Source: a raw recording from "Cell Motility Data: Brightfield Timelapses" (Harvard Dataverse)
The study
Human lung fibroblasts (CCL-151) were encapsulated in PEG hydrogels carrying the adhesion peptide RGDS, with or without a collagen mimetic peptide (CMP1a), and filmed at 37 C to compare how they move. There are 6 movies for each condition.

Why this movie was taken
It is one of the recordings of the 10 mM collagen mimetic peptide condition (Gel3, Image1); control gels have no such peptide. It was not chosen for what it shows and may be uneventful. Brightfield, no label, so grey levels report only how the sample transmits and refracts light. Single panel, one 2D image per time point as deposited, 25 frames 30 min apart, 0 to 12 h, where 0 is one day (24 h) after encapsulation. Scale 1.248 µm per pixel, field about 639 µm wide. No treatment is given during filming. Limits: the gel is three-dimensional, so objects may be out of focus and depth is not resolved; gel drift is not corrected, so shared displacement of the whole field is not cell movement; contrast was set once for this movie and separately for others, so brightness cannot be compared between movies. No clock or scale bar is stated to be printed.

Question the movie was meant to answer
How do fibroblasts in a gel with the collagen mimetic peptide move and change shape over 12 h, if at all?

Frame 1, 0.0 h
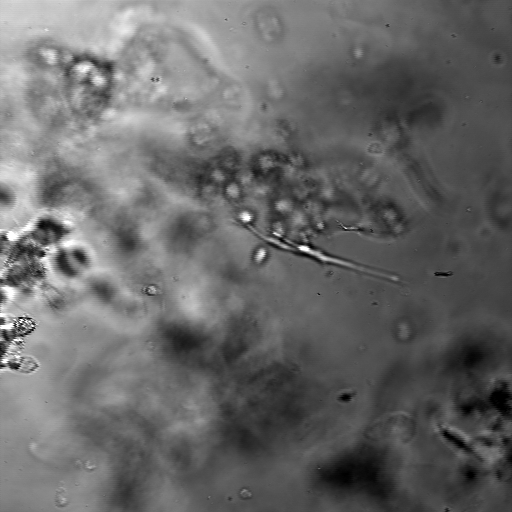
Human lung fibroblasts are held here in a synthetic PEG network that offers them little except the RGDS peptide, which integrins bind so that actin and myosin can pull on the gel. In matrices like this, a fibroblast usually starts round, pushes out thin protrusions, then elongates and moves only if the mesh yields, is degraded by its proteases or offers gaps. The collagen mimetic peptide, designed to imitate collagen's triple helix, may add structure or further cues. Whether it changes motility needs the peptide-free gels; this movie can only show what cells do in its presence.

One day after encapsulation, few cells look clearly spread. Compact bodies roughly 15 to 30 µm across, some granular and grouped at the left edge, are probably rounded fibroblasts that have not extended or are no longer healthy. The refractile strand near the centre, over 200 µm long, could be one very elongated fibroblast or several end to end, but its stiff, smooth outline also fits a fibre. The granular mass beside it could be clustered cells or aggregated peptide and gel. Without a label, shape alone does not settle these identities; protrusion, retraction or movement independent of the gel would point to living cells.

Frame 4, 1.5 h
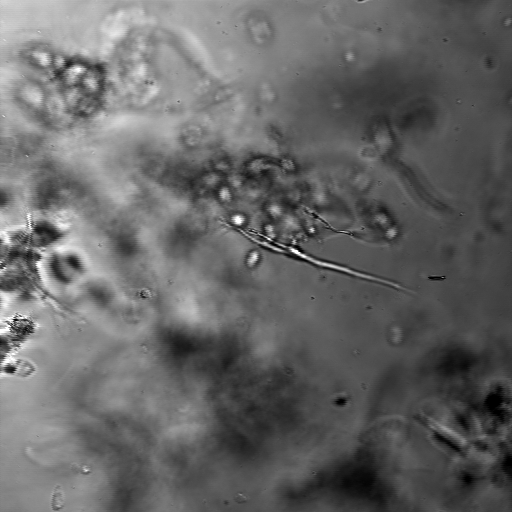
Some of these fibroblasts are alive and actively extending, so the peptide-containing gel permits protrusion in at least parts of this field. Compact bodies and small debris shift together by roughly 10 µm, which is gel drift. Against that background, the far tip of the central strand advances about 25-30 µm away from the granular mass, mostly after 0.5 h, and becomes finely tapered. That favours an elongated fibroblast, or several end to end, over the inert fibre I left open.

The longest advance belongs to the thin process beside the mass, which lengthens back along it by about 40 µm, half of that before 0.5 h. A spindle-shaped cell at the lower right pushes its front out by about 25 µm, the elongated body above and to the right of the strand extends its lower end by roughly 20 µm, and slender processes emerge from the left-edge group. Actin assembly probably drives these tips while integrins grip RGDS; softened mesh or gaps may give them room. Some apparent lengthening could be cells tilting into focus. Most rounded bodies only ride the drift, so activity is uneven, and the peptide's own contribution remains untested here.

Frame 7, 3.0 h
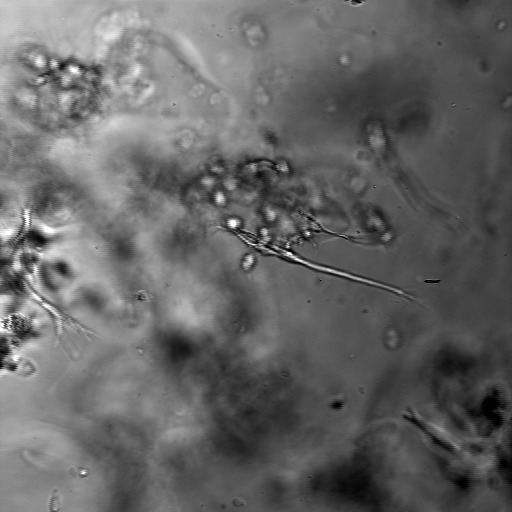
A fibroblast in the left-edge group is building a branched leading end, so that group includes at least one living, exploring cell and is not all failing cells. Its process thickens into a trunk whose end splays, from two faint branches to at least four fine ones, with the front about 20-25 µm farther out after drift is subtracted. A second process, from this cell or a neighbour, lengthens the opposite way by roughly 10 µm.

The central cell's free tip also advances about 25 µm and stays finely split, while its rear barely moves. This is elongation with little net migration. The lower-right spindle gains some 10-15 µm with a forked tip, and the upper-right cell's lower end now looks split.

Branching probably reflects several actin-driven tips probing the mesh, with integrin grip keeping some and others withdrawing. Sharper focus may exaggerate trunk thickening. Isolated rounded bodies still only drift.

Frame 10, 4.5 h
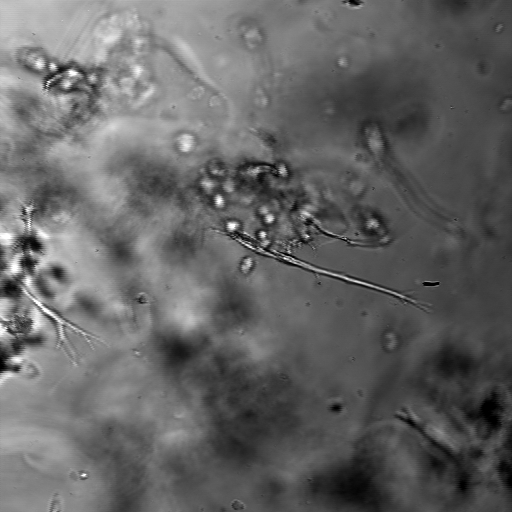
The fibroblasts are now mostly consolidating and branching their ends rather than rapidly lengthening. After drift is subtracted, the left-edge cell's longest branch gains about 10-15 µm, less than before, while its trunk and older branches stay sharply defined. The opposite process in that group extends roughly 10 µm and grows fine side spikes.

The central cell's leading tip barely advances; its faint taper becomes a distinct fork. Its other end reaches slightly backward, by about 10 µm, so the cell is spreading both ways without clear migration. The lower-right spindle also advances about 10 µm behind a wider fork.

Probably actin is filling some exploratory spikes into sturdier branches where integrins hold, while mesh resistance limits advance and tension between two anchored ends keeps the cell body in place. The compact granular group at the upper left sharpens and develops a bright curved edge, and an isolated round body brightens; either could be a shape change, but movement through focus is as likely.

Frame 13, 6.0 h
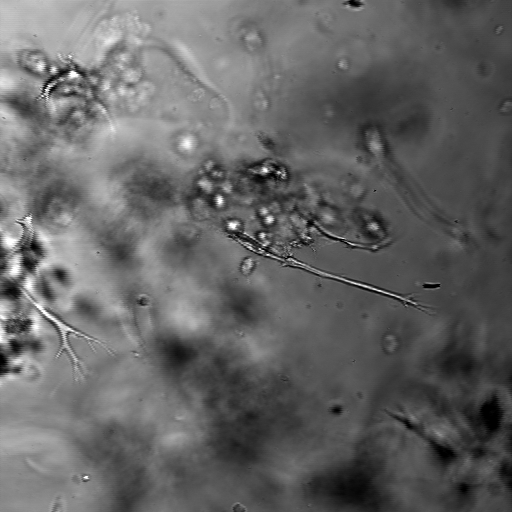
Some fibroblasts are turning two-way spreading into polarity, with one end advancing while the other lets go. In the left-edge group, the branched front gains about 13-17 µm after drift is subtracted and its branch point moves forward about 10 µm. The opposite process shortens by roughly 10 µm, thickening and bending. If one cell owns both, it is starting to migrate.

The central cell withdraws its rear by about 15 µm, mostly after 5.0 h, more than undoing its earlier backward reach. Its front gains only some 4 µm, so it shortens. Probably integrin grip fails at the weaker end and myosin pulls it in, though tilting out of focus could exaggerate this.

At the upper left, the bright edge grows into a spiky arc around the granular group, and a tapered process emerges below by 5.5 h. This favours a spreading fibroblast over the focus shift I thought equally likely. The lower-right spindle extends about 15 µm.

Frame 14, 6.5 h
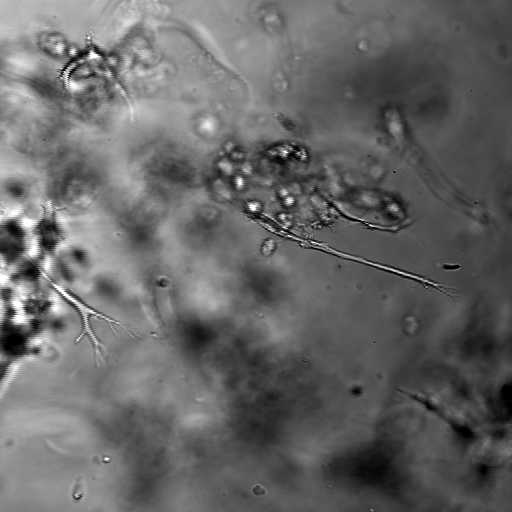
The fibroblasts keep remodelling their ends while their bodies stay largely anchored. The whole field jumps about 34 µm in one interval; the other gels I compared jump in this same interval, so the stage probably moved rather than this gel. After that is subtracted, most advances are only 5-9 µm. In the left-edge group, the longest branch gains about 6 µm while its branch point barely moves, so growth is now confined to the fine tips. The opposite process shortens by perhaps another 5 µm and its bent stalk becomes a broader end with several splayed spikes. This retraction fits the polarity I proposed, but the new spikes suggest that end is still probing, and its ownership remains unclear.

The central cell's front gains about 8 µm while its rear holds, so its earlier withdrawal was a single episode rather than steady rear release. Probably integrin grip has resumed there.

At the upper left, the tapered process extends about 8 µm and now joins the spiky arc, strengthening the case for a spreading cell, although sharper focus contributes. Isolated round bodies still do not move on their own.

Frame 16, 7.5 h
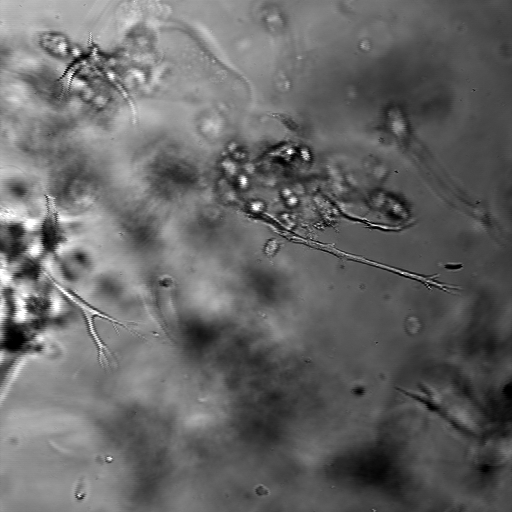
The fibroblasts are selecting among their exploratory tips, keeping some and withdrawing others, while their bodies stay anchored. In the left-edge group, the branched front's longest arm reaches roughly 10 µm farther after drift is subtracted and its branch point advances about 5 µm, yet a short side branch disappears. The opposite process regains some 7 µm by 7.0 h, then holds as its sideways spike vanishes and the end narrows. This reversal weakens the migration I proposed: that end is fluctuating rather than steadily releasing.

The central cell's front makes no clear net gain, but its fine fan becomes fewer, sturdier prongs with a side spur. Probably integrin-held tips gain actin bundles while weakly gripped ones collapse.

The upper-left arc resolves into separate curved processes, and its tapered process gains about 6 µm, supporting a spreading cell. The upper-right cell's lower end also reaches faintly farther, perhaps 15-20 µm. A small body above the granular mass now shows a thin process, although a focus change could reveal it.

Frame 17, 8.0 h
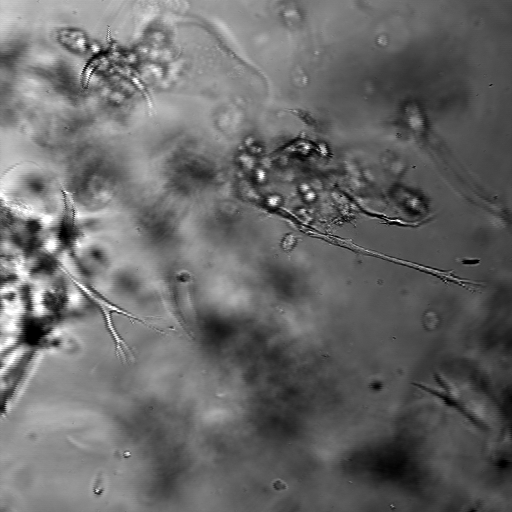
The fibroblasts pause in net extension and continue sorting tips, so most of the larger advances of earlier hours are absent. The whole field jumps about 22 µm, again in the same interval as the other gels I compared and so probably with the stage; after that is subtracted, the left-edge cell's branch point and longest arm barely move. A short side branch on that arm shrinks from roughly 14 to 6 µm, while the lower arm's spread tips gain at most a few micrometres. The opposite end also holds, with perhaps a fine new spike, fitting fluctuation rather than steady rear release.

The central cell's front gains only about 6 µm and bears a finer fringe of spikes. The upper-left cell's separate curved arms draw together into one sturdier sickle-shaped process, although focus may contribute. The lower-right spindle's main tip holds while its side prong lengthens slightly, perhaps 5-8 µm.

Probably actin polymerization still renews the tips, but mesh resistance and balanced pull between integrin-held ends keep the bodies anchored. A straight process below the left-edge group now shows its end because the jump brings it into view, not because it grew.

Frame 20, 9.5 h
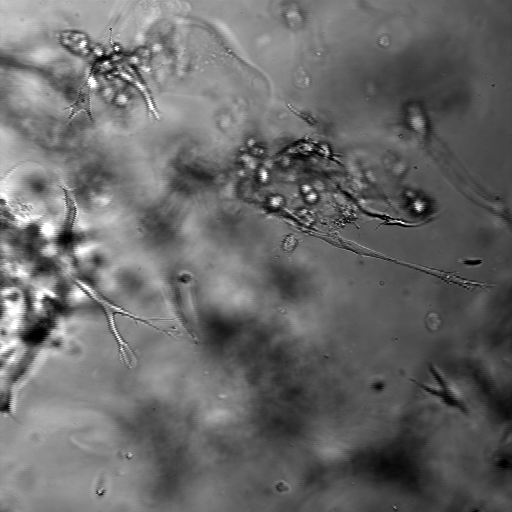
The pause at 8.0 h was local and brief: the upper-left fibroblast now makes one of the larger advances of the movie. Its sickle-shaped process straightens and splits into a splayed foot, and its tips move out some 35-45 µm with only about 3 µm of gel drift. The move is fastest before 8.5 h and slows afterwards. Probably actin assembly drove the tip into a softened or open path, and several prongs gripped where resistance returned. Its second process gains only about 6 µm.

The lower-right spindle gives the clearest hint of migration so far: its side prong extends roughly 15 µm and its main tip somewhat less, while its opposite end shortens by about 35 µm, mostly after 8.5 h. Probably myosin pulls in a released rear, although tilting out of focus could exaggerate this.

The central cell's front gains about 10 µm, and the process beside the mass grows side spikes. The left-edge cell stays anchored, its branch point nearly still, but a fine straight thread from its longest arm lengthens by some 10-15 µm and almost reaches the outline of a slender neighbouring cell in projection. Isolated round bodies still only drift.

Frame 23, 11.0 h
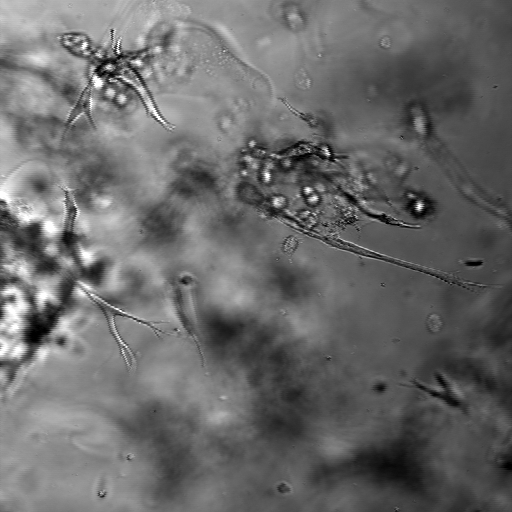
The fibroblasts are reallocating protrusions, advancing some while releasing others, with bodies still largely anchored. The slender cell beside the left-edge branched front extends its lower tip by about 28 µm, faster after 10.0 h. Meanwhile, the nearby branched arm's sturdy end draws back by roughly 10-15 µm, leaving fine threads, probably retraction fibres. A separate straight thread from that arm, already there before the retraction, meets the slender cell's outline in projection at 10.0 h. Contact repulsion is therefore possible, but depth is unresolved, so true contact is unproven.

The process beside the granular mass loses the curved end beneath a round body between 10.5 and 11.0 h, shortening by some 20 µm and straightening. Probably a tensed adhesion failed and myosin pulled it in.

The upper-left fibroblast lengthens both processes by about 20 µm and adds a second spike on the opposite side, so it spreads rather than polarizes. The lower-right spindle's main tip gains about 17 µm, but its side prong retracts by about 13 µm and its rear holds, so the forward shift of its rear pauses here. The small body above the mass extends its process by about 13 µm, favouring a living cell.

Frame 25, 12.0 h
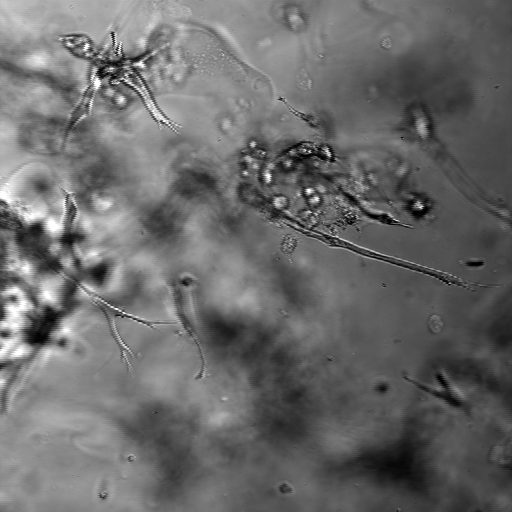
The fibroblasts end the movie still exchanging one protrusion for another, and no cell body clearly shifts in this last hour. With only 1-2 µm of gel drift, the left-edge cell's trunk and lower arm thin, and the split between its arms recedes some 15-25 µm, mostly after 11.5 h, leaving a spur where they had joined. Its fan of tips is mostly withdrawn, so what remains is the straight thread that already ran to the slender neighbour's outline. Probably myosin pulls cytoplasm back while a few adhesions hold the thread taut; cell contact remains unproven, and focus may exaggerate the thinning.

The slender cell extends its lower tip about 12-15 µm into a blunt, hooked end. The upper-left fibroblast's splayed foot loses a prong but lengthens the one beside it by about 10 µm, its second, tapered process splays at the tip, and a straighter third process shows that may partly be coming into focus. The process beside the mass shortens by about 10 µm, and the central cell's front holds.

Over 12 h, most cells in this peptide-containing gel elongated, branched and retracted far more than they travelled. The lower-right spindle is the likely exception, because its front and visible rear have shifted about 100 and 75 µm the same way since 0 h.

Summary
These fibroblasts explore a synthetic mesh by extending protrusions, probably through actin assembly, gripping RGDS through integrins and retracting weakly held ends by myosin pull. At 0 h few look spread. By 4.5 h the left-edge cell has a branched front. The central cell's tip has advanced about 50 µm beyond gel drift; it gains some 85 µm by 12 h, while its rear shifts only about 10-20 µm. Most of this elongation comes early. From 6 to 8 h cells mainly replace and sort tips. The upper-left cell changes from a compact granular form at 0 h into a many-armed one, with its largest advance between 8.0 and 9.5 h. By 12 h the left-edge fork has receded and the process beside the granular mass has shortened. The lower-right spindle's front moves about 100 µm and its visible rear about 75 µm the same way.

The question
This movie answers partly. Fibroblasts in this peptide-containing gel change shape strongly, by elongating (central cell, 0 to 4.5 h), branching (left edge, 1.5 to 9.5 h), spreading from a compact form (upper left, 4.5 to 12 h) and retracting (left edge and beside the mass, 9.5 to 12 h). Most stay in place. The lower-right spindle probably migrated, its front leading from 0 h and its rear following mainly between 8.0 and 9.5 h, but its nucleus is unseen and an oblique cell sliding through focus could mimic this. Several rounded bodies move only with the gel. In two control fields without the peptide, fibroblasts also send out long processes, branch and stay largely anchored, with single tips advancing about 80 µm within 6 to 9 h. These behaviours therefore do not require the peptide. Whether it changes their rate or frequency cannot be judged from so few fields.

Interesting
1. The curved process beside the granular mass follows, from 4.5 to 9.5 h, an outline already faintly present at 0 h. Gel domains, perhaps peptide-rich, may guide cells along their boundaries. A second 10 mM field also shows granular bands and smooth outlines, and I saw no such outlines in two control fields. Confidence is low to moderate, since the outline could belong to a cell and the fields are few. Fluorescent peptide, local stiffness mapping and cell-free gels would test it.

2. The left-edge cell's straight thread reaches the slender neighbour's outline by 10.0 h; the sturdy prong beside it then retracts, and the fork recedes by 12 h. Cells that repel on contact can collapse protrusions suddenly [PMC4509518], and the order fits, but the thread itself persists, so chance adhesion failure is as likely. Confidence is low because depth is unresolved. Confocal imaging of membrane-labelled cells, comparing retraction with and without contact, would separate them.

3. The upper-left cell spreads more than a day after encapsulation, while nearby round bodies do not. Late spreading of this kind also occurs in a control field, so it does not depend on the peptide. Local matrix softening by proteases could set the delay, or the round bodies could be dead. Confidence is high in the late spreading, low in its cause. Viability dye, a fluorogenic protease substrate and a protease inhibitor would test this.

